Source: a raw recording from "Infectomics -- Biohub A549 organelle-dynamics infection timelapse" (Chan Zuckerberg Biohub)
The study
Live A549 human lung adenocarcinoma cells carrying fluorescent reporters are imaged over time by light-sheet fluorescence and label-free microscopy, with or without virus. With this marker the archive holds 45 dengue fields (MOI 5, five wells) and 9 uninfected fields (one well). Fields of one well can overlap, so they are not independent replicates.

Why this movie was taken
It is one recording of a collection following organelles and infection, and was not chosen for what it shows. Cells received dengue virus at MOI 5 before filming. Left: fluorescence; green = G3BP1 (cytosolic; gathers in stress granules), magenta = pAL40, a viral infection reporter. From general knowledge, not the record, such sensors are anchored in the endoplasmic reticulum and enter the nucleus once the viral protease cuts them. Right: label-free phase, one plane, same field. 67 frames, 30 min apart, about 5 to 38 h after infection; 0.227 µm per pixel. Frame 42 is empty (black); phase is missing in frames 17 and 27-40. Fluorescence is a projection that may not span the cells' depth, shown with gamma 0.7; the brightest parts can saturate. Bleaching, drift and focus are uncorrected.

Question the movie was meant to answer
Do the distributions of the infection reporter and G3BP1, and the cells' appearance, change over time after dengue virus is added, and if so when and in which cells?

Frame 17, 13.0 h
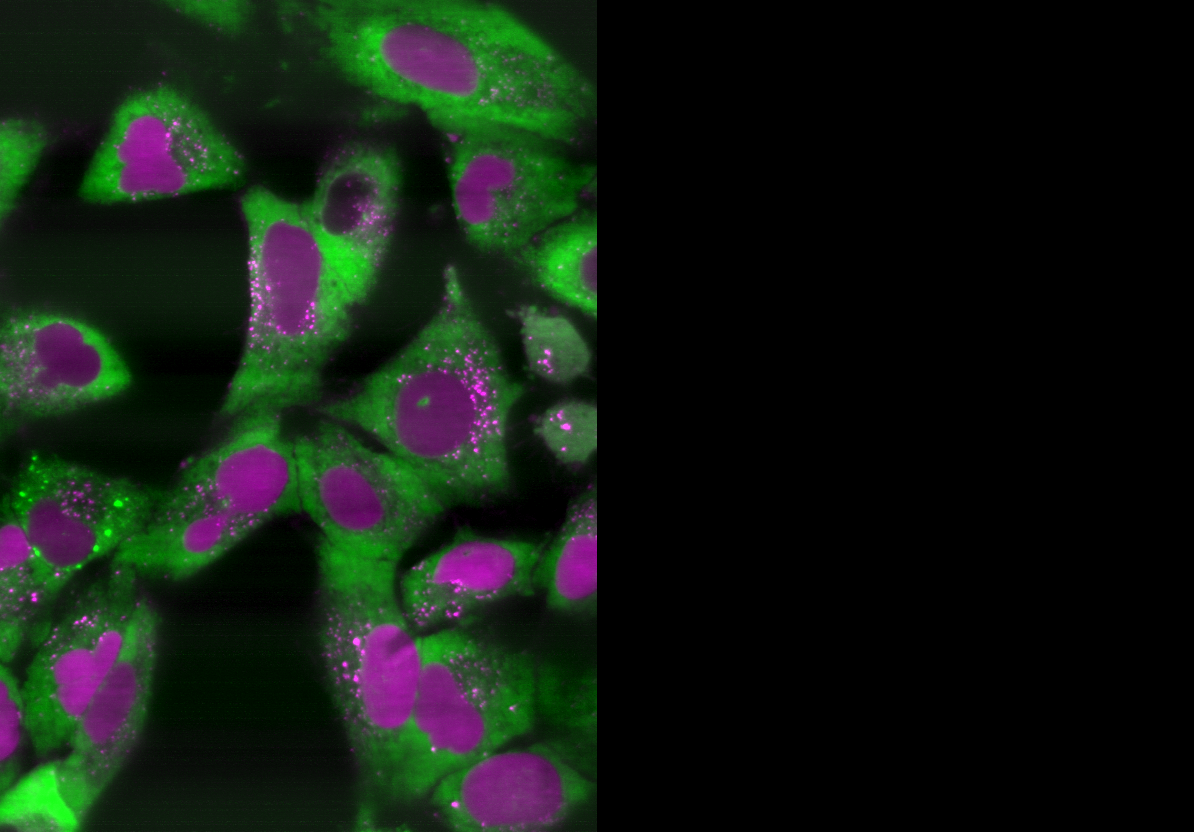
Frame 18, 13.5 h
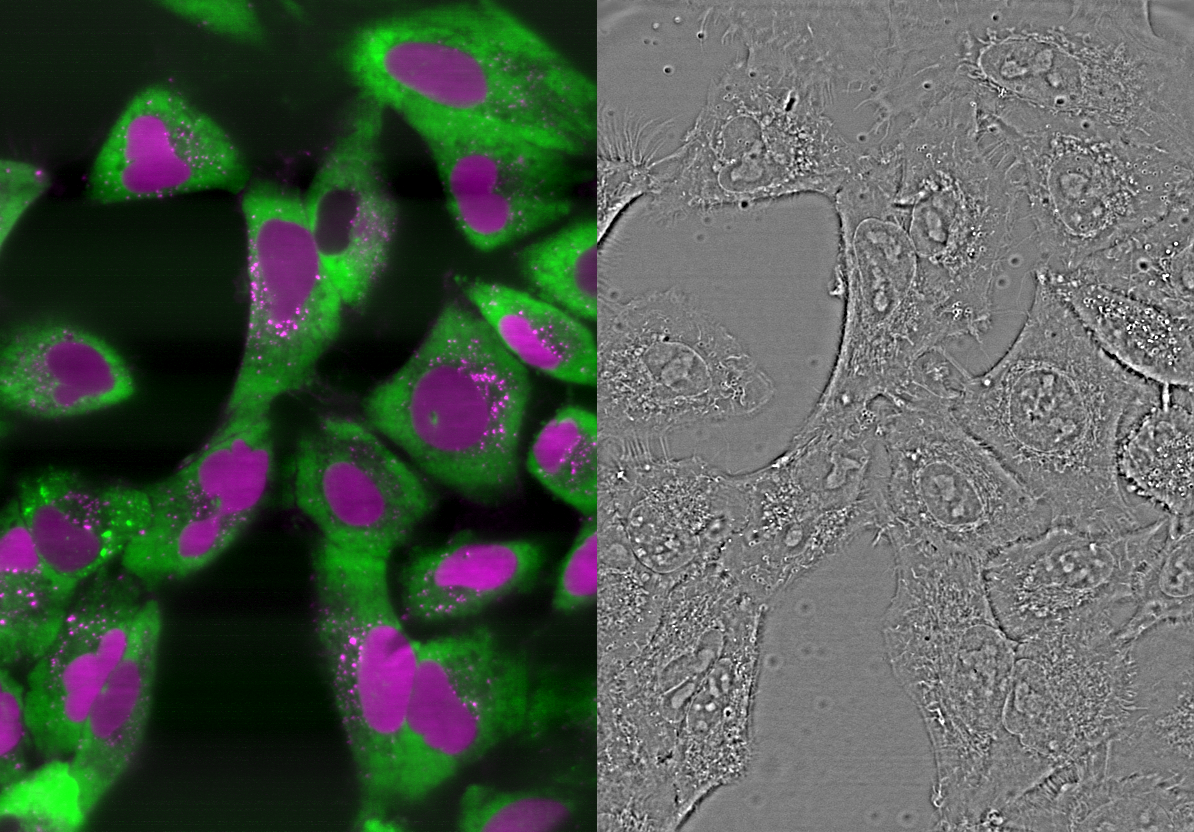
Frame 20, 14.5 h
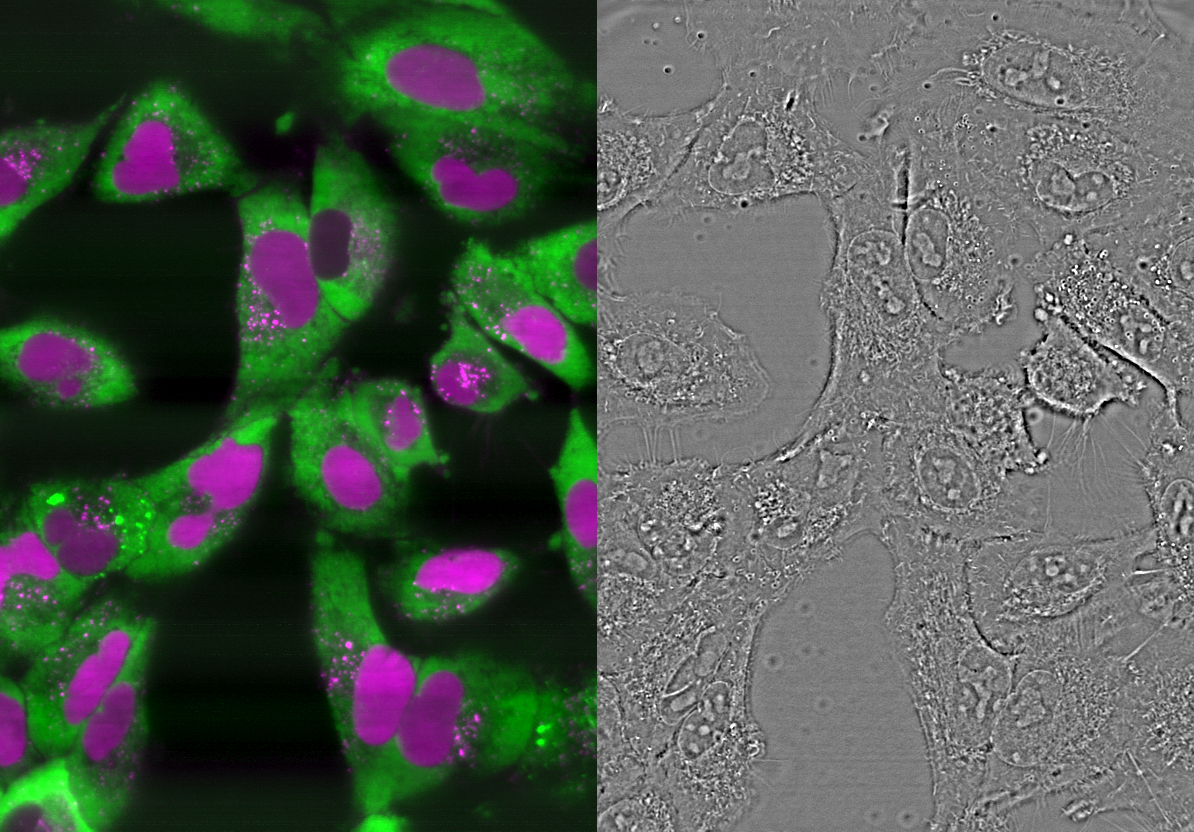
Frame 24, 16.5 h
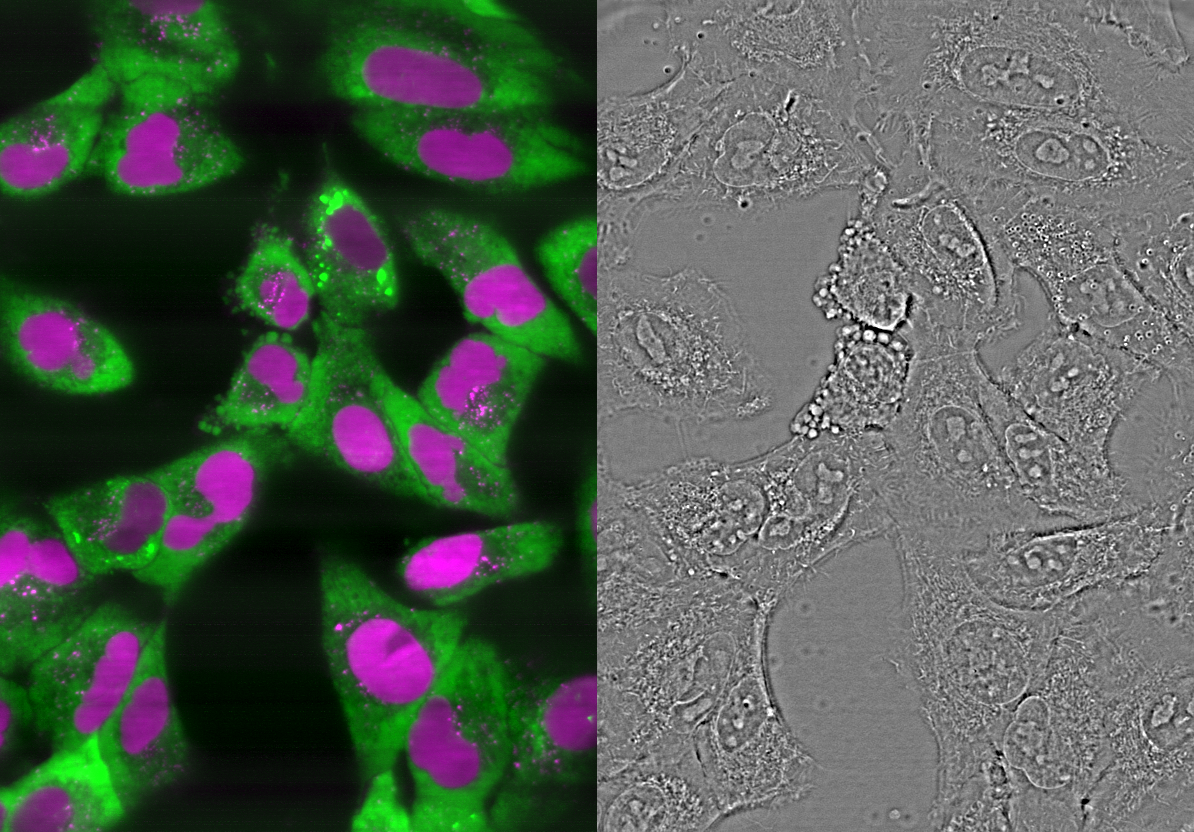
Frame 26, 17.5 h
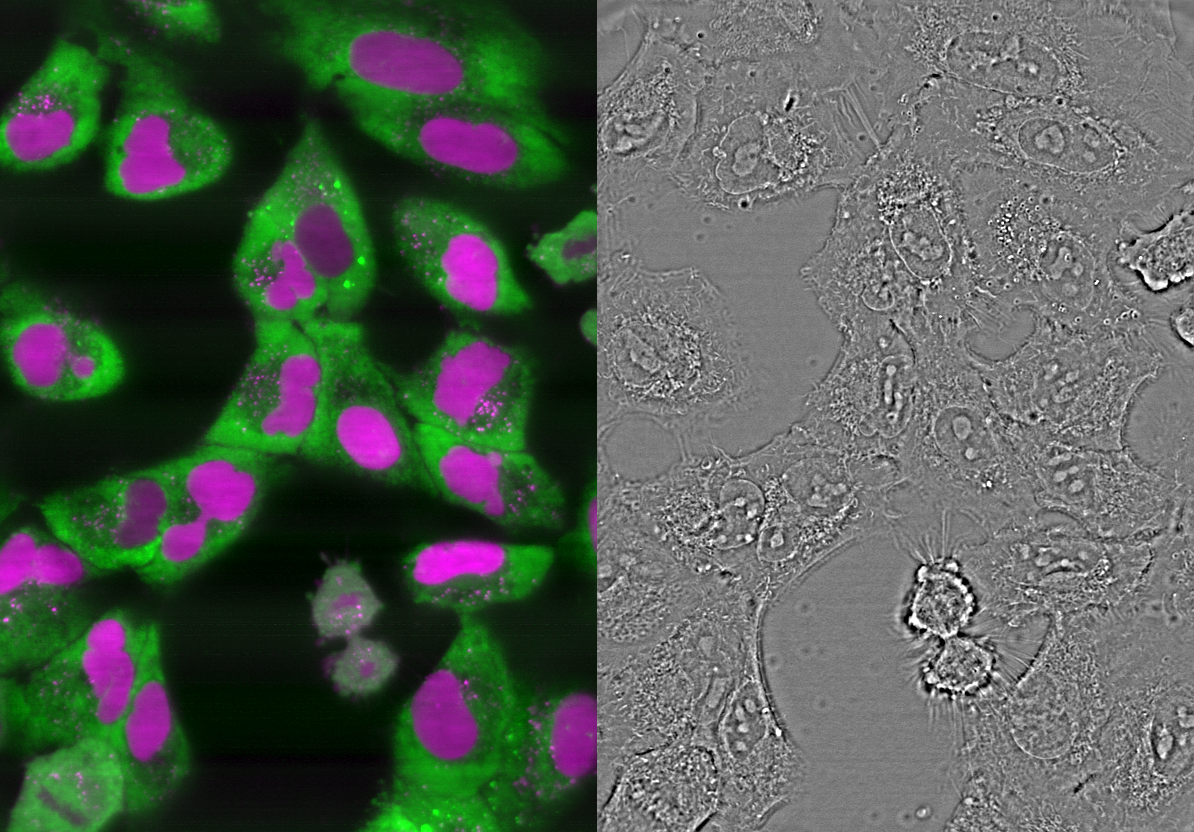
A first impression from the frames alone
Two kinds of G3BP1 granule: brief and coarsening early, small and long-lived late. Seen: in the two early cells, whose nuclear pAL40 is low, foci appear within about 0.5-1 h, become fewer and larger, then mostly disperse within about 2-5 h. In later, strongly pAL40-positive cells many foci stay small for hours, and in the lobed-nucleus cell for about 14 h, without merging into a few large bodies. Known: stress granules commonly coarsen by fusion and dissolve when translation resumes. Inference: the late foci may have different composition or anchoring, for example tethered to ER or altered by viral RNA or protein, or they may be continually rebuilt. The notes treat all foci as one response.

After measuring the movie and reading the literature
Dengue-cell G3BP1 granules: no clear two classes
In 122 granule episodes from five movies of dengue-infected lung cells, clumps of the protein G3BP1 lasted from 1.5 to more than 13 hours, but lifetime and size formed one broad spread rather than two classes, and at least 14 of 45 episodes in strongly reporter-positive cells were brief.

What decides the question first: the tests that would separate two granule types, composition and drug response, cannot be run on these movies. Only size, number, lifetime and reporter level can be measured.

After dengue virus is added, some A549 cells gather cytosolic G3BP1 into foci. The first reader proposed brief, coarsening foci in early, dim-reporter cells and small, long-lived foci in later, bright ones. Three of the four named cells have the described lifetimes. The lower-left and upper cells hold foci for about 4-5 h, starting small and enlarging within an hour; the lobed-nucleus cell holds them for about 13 h. The fourth, late and with reporter about as bright as the lobed cell, clears 20-38 foci in about 4 h. Size does not fit either: the lobed cell's foci have weighted area 30 px against 35 and 34 in the early cells, and they cluster by the nucleus before the cell fragments.

Across five dengue fields I measured 122 episodes, against none in one uninfected field. Of 45 complete ones, lifetimes spread from 1.5 to 9 h, plus one of 16.5 h. One-component fits beat two for lifetime and size. Lifetime does not follow nuclear pAL40 (rho 0.09); at least 14 of 45 episodes in strongly positive cells are late and brief, and 3 of 11 early ones last 6 h or more.

Some results go the reader's way. Median survival is 4.0 h for onset before frame 30 and 8.0 h after (14 vs 86 episodes, p 0.05), and the nine dimmest episodes are shorter (p 0.016), though nearby cut-offs fail. Focus number falls in early episodes and stays flat later. Late foci are modestly smaller in the main movie (p 0.03), and pooled under one of five other thresholds (p 0.003). A gradual shift with time is thus possible; two kinds are not shown.

The projection, shrinking and saturation can distort size and join overlapping foci; half-hour sampling hides fusion; 77 of 122 episodes are cut short. None of these explains the foci themselves, which the uninfected field lacks.

The best reading is one broad range of condensates. That they are stress granules, and that lifetime follows translation, is inference. The strongest rival is a mixture with RNase L-dependent bodies, known in A549 (PMC7008361); dengue activates RNase L in most infected A549 cells (PMC8177694). Transient virus-induced granules are known for hepatitis C (reviewed in PMC4996823). The record has no paper. Staining PABP and poly(A) after live tracking, with RNase L or PKR knockout cells, would decide.

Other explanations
1) Two bodies of different composition, such as PKR-driven stress granules and RNase L-dependent bodies (RLBs). About 20%. For: A549 cells make small RLBs (PMC7008361); dengue activates RNase L in most infected A549 cells (PMC8177694); early episodes lose foci faster. Against: in the four named cells small size and long life do not go together, and published RLBs can fuse. Untested: composition.
2) ER tethering or viral RNA/protein prevents merging of late foci. About 5%. Against: late foci enlarge and gather. Untested: no ER or RNA marker.
3) Sampling, focus or disturbance shaping apparent lifetime and size. About 10%. For: 23 of 100 onsets fall in frames 38-43, around the 30-40 px stage jump; 30-min sampling cannot resolve fusion; the depth covered may be incomplete. Against: foci appear in many other frames, and the uninfected field with a similar jump has no episodes.
4) pAL40 bleed-through as the main source: unlikely; foci with substantial magenta were removed and merged views show them green.

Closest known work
Nearest opened: PMC7008361 (passages). A549 cells with poly(I:C) make small spherical G3BP1-positive RLBs, distinct from larger PKR-dependent stress granules. Same: cell line, G3BP1 foci of differing size. Differs: dsRNA lipofection, classes defined by composition and genetics. Left as new: only lifetimes of G3BP1 foci in living dengue-infected cells set against a protease reporter.
PMC8177694 (opened, passages): dengue in A549 activates RNase L in most but not all infected cells. Differs: fixed smFISH; no G3BP1 lifetimes in the passages read.
PMC4996823 (review, opened, passages): cites Ruggieri 2012, dynamic assembly and disassembly of stress granules in hepatitis C with interferon, and says dengue blocks arsenite-induced granules. Ruggieri itself not opened.
PMC13426940 (not opened; abstract): adenovirus mutants give RLB-like granules or stress granules by the sensor engaged.
PMC9640912 (not opened; abstract): live protease-cleaved dengue reporter; ER, not G3BP1.

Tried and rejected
Early spot detectors counted about 50 false spots per frame, mostly at cell edges; episodes were therefore called per cell with contrast and count thresholds, after which the uninfected field gave none. First tracking broke at the frame 41-43 jump and was redone with registration. Mixtures, pAL40 and onset splits and five threshold sets gave no stable second class. Limits: 77 of 122 episodes are cut by track loss, cell death or movie limits; touching cells can swap (A2 cell 27); the long B2 episode (frames 18-50) is in a very bright cell whose foci blur into bright patches, so it is weak evidence; perinuclear masses over 150 px were not counted; foci were detected from one projection, shrunk and saturating, so absolute size is unreliable and nearby foci can overlap into one; the reporter level is a projection value. One uninfected field of one well was opened. Checks returned nothing and support nothing. The lobed cell rounded and fragmented at frames 64-65 while its brief neighbour survived: one pair, not a claim.

